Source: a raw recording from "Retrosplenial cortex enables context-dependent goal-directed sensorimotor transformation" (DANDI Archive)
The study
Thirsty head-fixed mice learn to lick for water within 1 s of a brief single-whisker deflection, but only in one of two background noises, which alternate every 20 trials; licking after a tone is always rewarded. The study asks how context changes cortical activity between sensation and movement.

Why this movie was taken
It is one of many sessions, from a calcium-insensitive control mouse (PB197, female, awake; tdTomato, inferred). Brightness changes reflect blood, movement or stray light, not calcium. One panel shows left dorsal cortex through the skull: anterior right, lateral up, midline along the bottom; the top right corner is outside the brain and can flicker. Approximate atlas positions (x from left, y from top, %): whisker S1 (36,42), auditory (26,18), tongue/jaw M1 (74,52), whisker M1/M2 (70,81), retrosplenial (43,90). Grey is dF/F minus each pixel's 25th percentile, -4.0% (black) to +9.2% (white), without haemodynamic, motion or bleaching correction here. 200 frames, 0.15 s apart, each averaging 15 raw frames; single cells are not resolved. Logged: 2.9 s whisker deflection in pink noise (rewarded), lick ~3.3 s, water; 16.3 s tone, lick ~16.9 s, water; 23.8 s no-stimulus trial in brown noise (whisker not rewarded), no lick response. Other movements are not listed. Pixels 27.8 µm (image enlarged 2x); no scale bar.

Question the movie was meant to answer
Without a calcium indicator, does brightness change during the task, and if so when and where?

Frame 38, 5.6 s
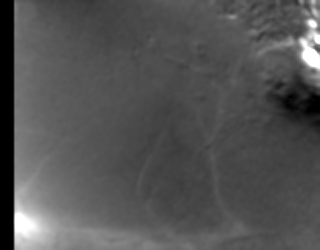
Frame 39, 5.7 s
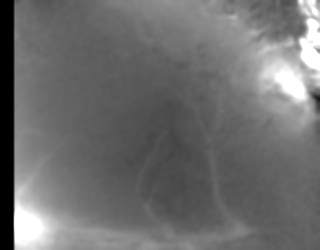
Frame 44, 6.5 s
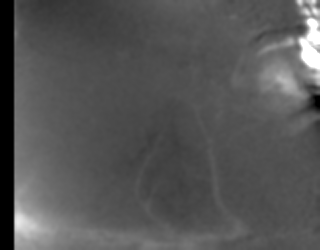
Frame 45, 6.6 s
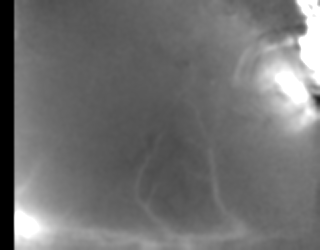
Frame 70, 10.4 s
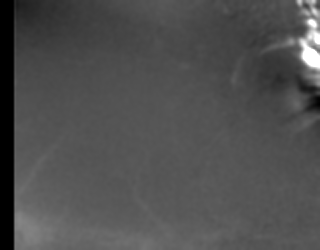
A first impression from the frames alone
A focal dark field with dark branches forms in the same place after both watered licks, outside whisker S1 and tongue/jaw M1. Seen: dark cortex with fine dark branches at about 5.1-7.2 s and again at 18.4-21.0 s. It appears one to two seconds after each logged lick, survives the one-frame release of the licking pattern (5.6 to 5.7 s, 18.8 to 18.9 s), and has the opposite sign to the neighbouring veins. Known: dilating arterioles and extra tissue blood absorb light over seconds, and limb or trunk sensorimotor cortex shows strong blood responses to body movement. Inferred: drinking may recruit paw or trunk movement, so this may be local functional hyperaemia in limb cortex rather than a whisker, auditory or tongue response. A calcium-free mouse would then carry a focal, task-timed dip that could be mistaken for late inhibition. Tongue/jaw M1 cannot be compared because it is shaded.

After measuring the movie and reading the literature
Blood-like dark patch follows licks and other movement
In three mice whose brain glow should not report nerve-cell calcium, a patch near the paw area, with vessel-like dark branches in two of them, grew darker two to four seconds after all seven watered licks, clearly in six, and also once with no logged lick, as expected if blood rises locally with movement.

The decisive tests of cause could not be run: there is no reflectance channel, arteriole diameter, paw video or raw image for displacement. What can be said is what the brightness does.

Both watered licks in this movie are followed by the same picture: fine branches darken between two medial veins, in a shallow dark field, while the veins brighten. The filter could have drawn dark edges beside bright veins, so I removed the veins and repeated it. The two episodes still match (r=0.92 in the branch area) and reach -0.134 and -0.152%, against quiet +0.034 +/- 0.020. The first filter put the troughs 2.6-2.75 s after the licks. The unfiltered trunk is a one-sided dip, unlike a shifted edge, and the change is slow and outlasts the licking shading. The pixel baseline and averaging cannot create that timing. The field measure itself is unreliable while shaded.

Across four tdTomato movies with logged licks, three mice, all 7 watered licks are followed by a negative change, 6 of them clear by my judgement; the PB196 one is weak. Only 4 of the 7 are within the lowest 8% of start times in their movie, and PB198 contributes a broad field more than branches. Two unwatered licks are unclear. Including a lick-free movie, 1 of 7 no-lick trials is clear: in PB196, the strongest event of that movie follows a trial with no logged lick response, near signs of movement. Weak bouts also occur in the lick-free movie. So the response is lick-associated here but not exclusive to licks.

The best reading is a local rise in blood linked to movement. Dilation and artery identity are inferred. The paper's forepaw rule lands inside the field at about (53,64)% (my scale), but the upper end lies near tongue/jaw S1. I put body or limb movement as main drive at about 50% and a licking-linked orofacial response at about 30%. One calcium-indicator lick trial activates this region; one event proves little.

The passages read in the source paper discuss controls for early calcium dynamics, not a late blood signal; its figures were unavailable. The nearest result I opened, PMC6893036, shows limb-cortex blood volume rising during running, not in frontal cortex. PMC8285666 saw other intrinsic signals in tdTomato mice in a lick task. What remains is a fresh example and a caution: in uncorrected one-colour imaging, a dip in this region two to three seconds after movement need not be inhibition.

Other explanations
(1) Licking- or drinking-linked orofacial response, reaching into tongue/jaw S1, about 30%: for, 7 of 7 watered licks go down and 6 of 7 no-lick trials do not; against, the PB196 event with no logged lick response (late licks are not listed). (2) Arousal, blood pressure or breathing acting on vessels generally, about 15% as main cause and probably contributing to vein brightening; against, dark branches are confined to one region in this movie. (3) Image shift or defocus, about 5%: raw displacement was not measurable; against, one-sided profile, opposite vessel signs, slow course. (4) Licking shading, about 5% for branches, about 20% for some of the broad field, including PB198 whose evidence is mainly field. (5) Filter edge effect beside bright veins: tested by excluding veins, branches remain; under 5%. (6) Late neuronal inhibition as a calcium signal: excluded if the tdTomato label, which is inferred, is right.

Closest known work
Nearest: PMC6893036 (opened, passages): locomotion raises blood volume and flow in forelimb/hindlimb S1 but not frontal cortex; differs in running and in direct reflectance/flow measurement. Nearest by task: PMC8285666 (opened, passages): whisker-lick mice with tdTomato controls; negative intrinsic signals about 1 s after a visual cue in visual cortex, positive in midline/frontal regions; no limb-area dip in the passages, Figure S3 not seen. PMC12119086 (opened, passages): GFP changes from blood occlusion, two-photon in V1/ACC. PMC8802326 (opened, passages): brief body motions drive somatosensory blood volume. PMC11931294 (opened, passages): early HbT fall in draining veins at locomotion. PMC7556878 (abstract only): locomotion dilates somatosensory arteries. Left as new: only the example, in an inert red fluorophore during this licking task, with its 2-3 s timing.

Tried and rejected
Broad band-pass maps show ringing from midline and shading; not used for field shape. Vein-adjacent sidelobes were a risk of the first filter; redone with veins excluded. Field contrast is falsely positive while shaded. The start-time comparison is overlapping and contains the events; in the 5 s trial movie it has only 51 starts, so it is descriptive, not a p value. PB196 and PB198 masks were chosen after seeing an event, so the first-event amplitudes are circular. The clip-wide 25th-percentile subtraction sets what counts as zero and can turn the reverse sign outside events (bright branches at rest) into apparent structure, but cannot create lick timing. Averaging 15 frames blurs timing by 0.15 s and hides fast motion; 0.8 px smoothing and the display limits cannot make the branches. Excerpts were chosen by others, and so few trials cannot give a response rate. In the jRGECO1a movie calcium hides any dip.

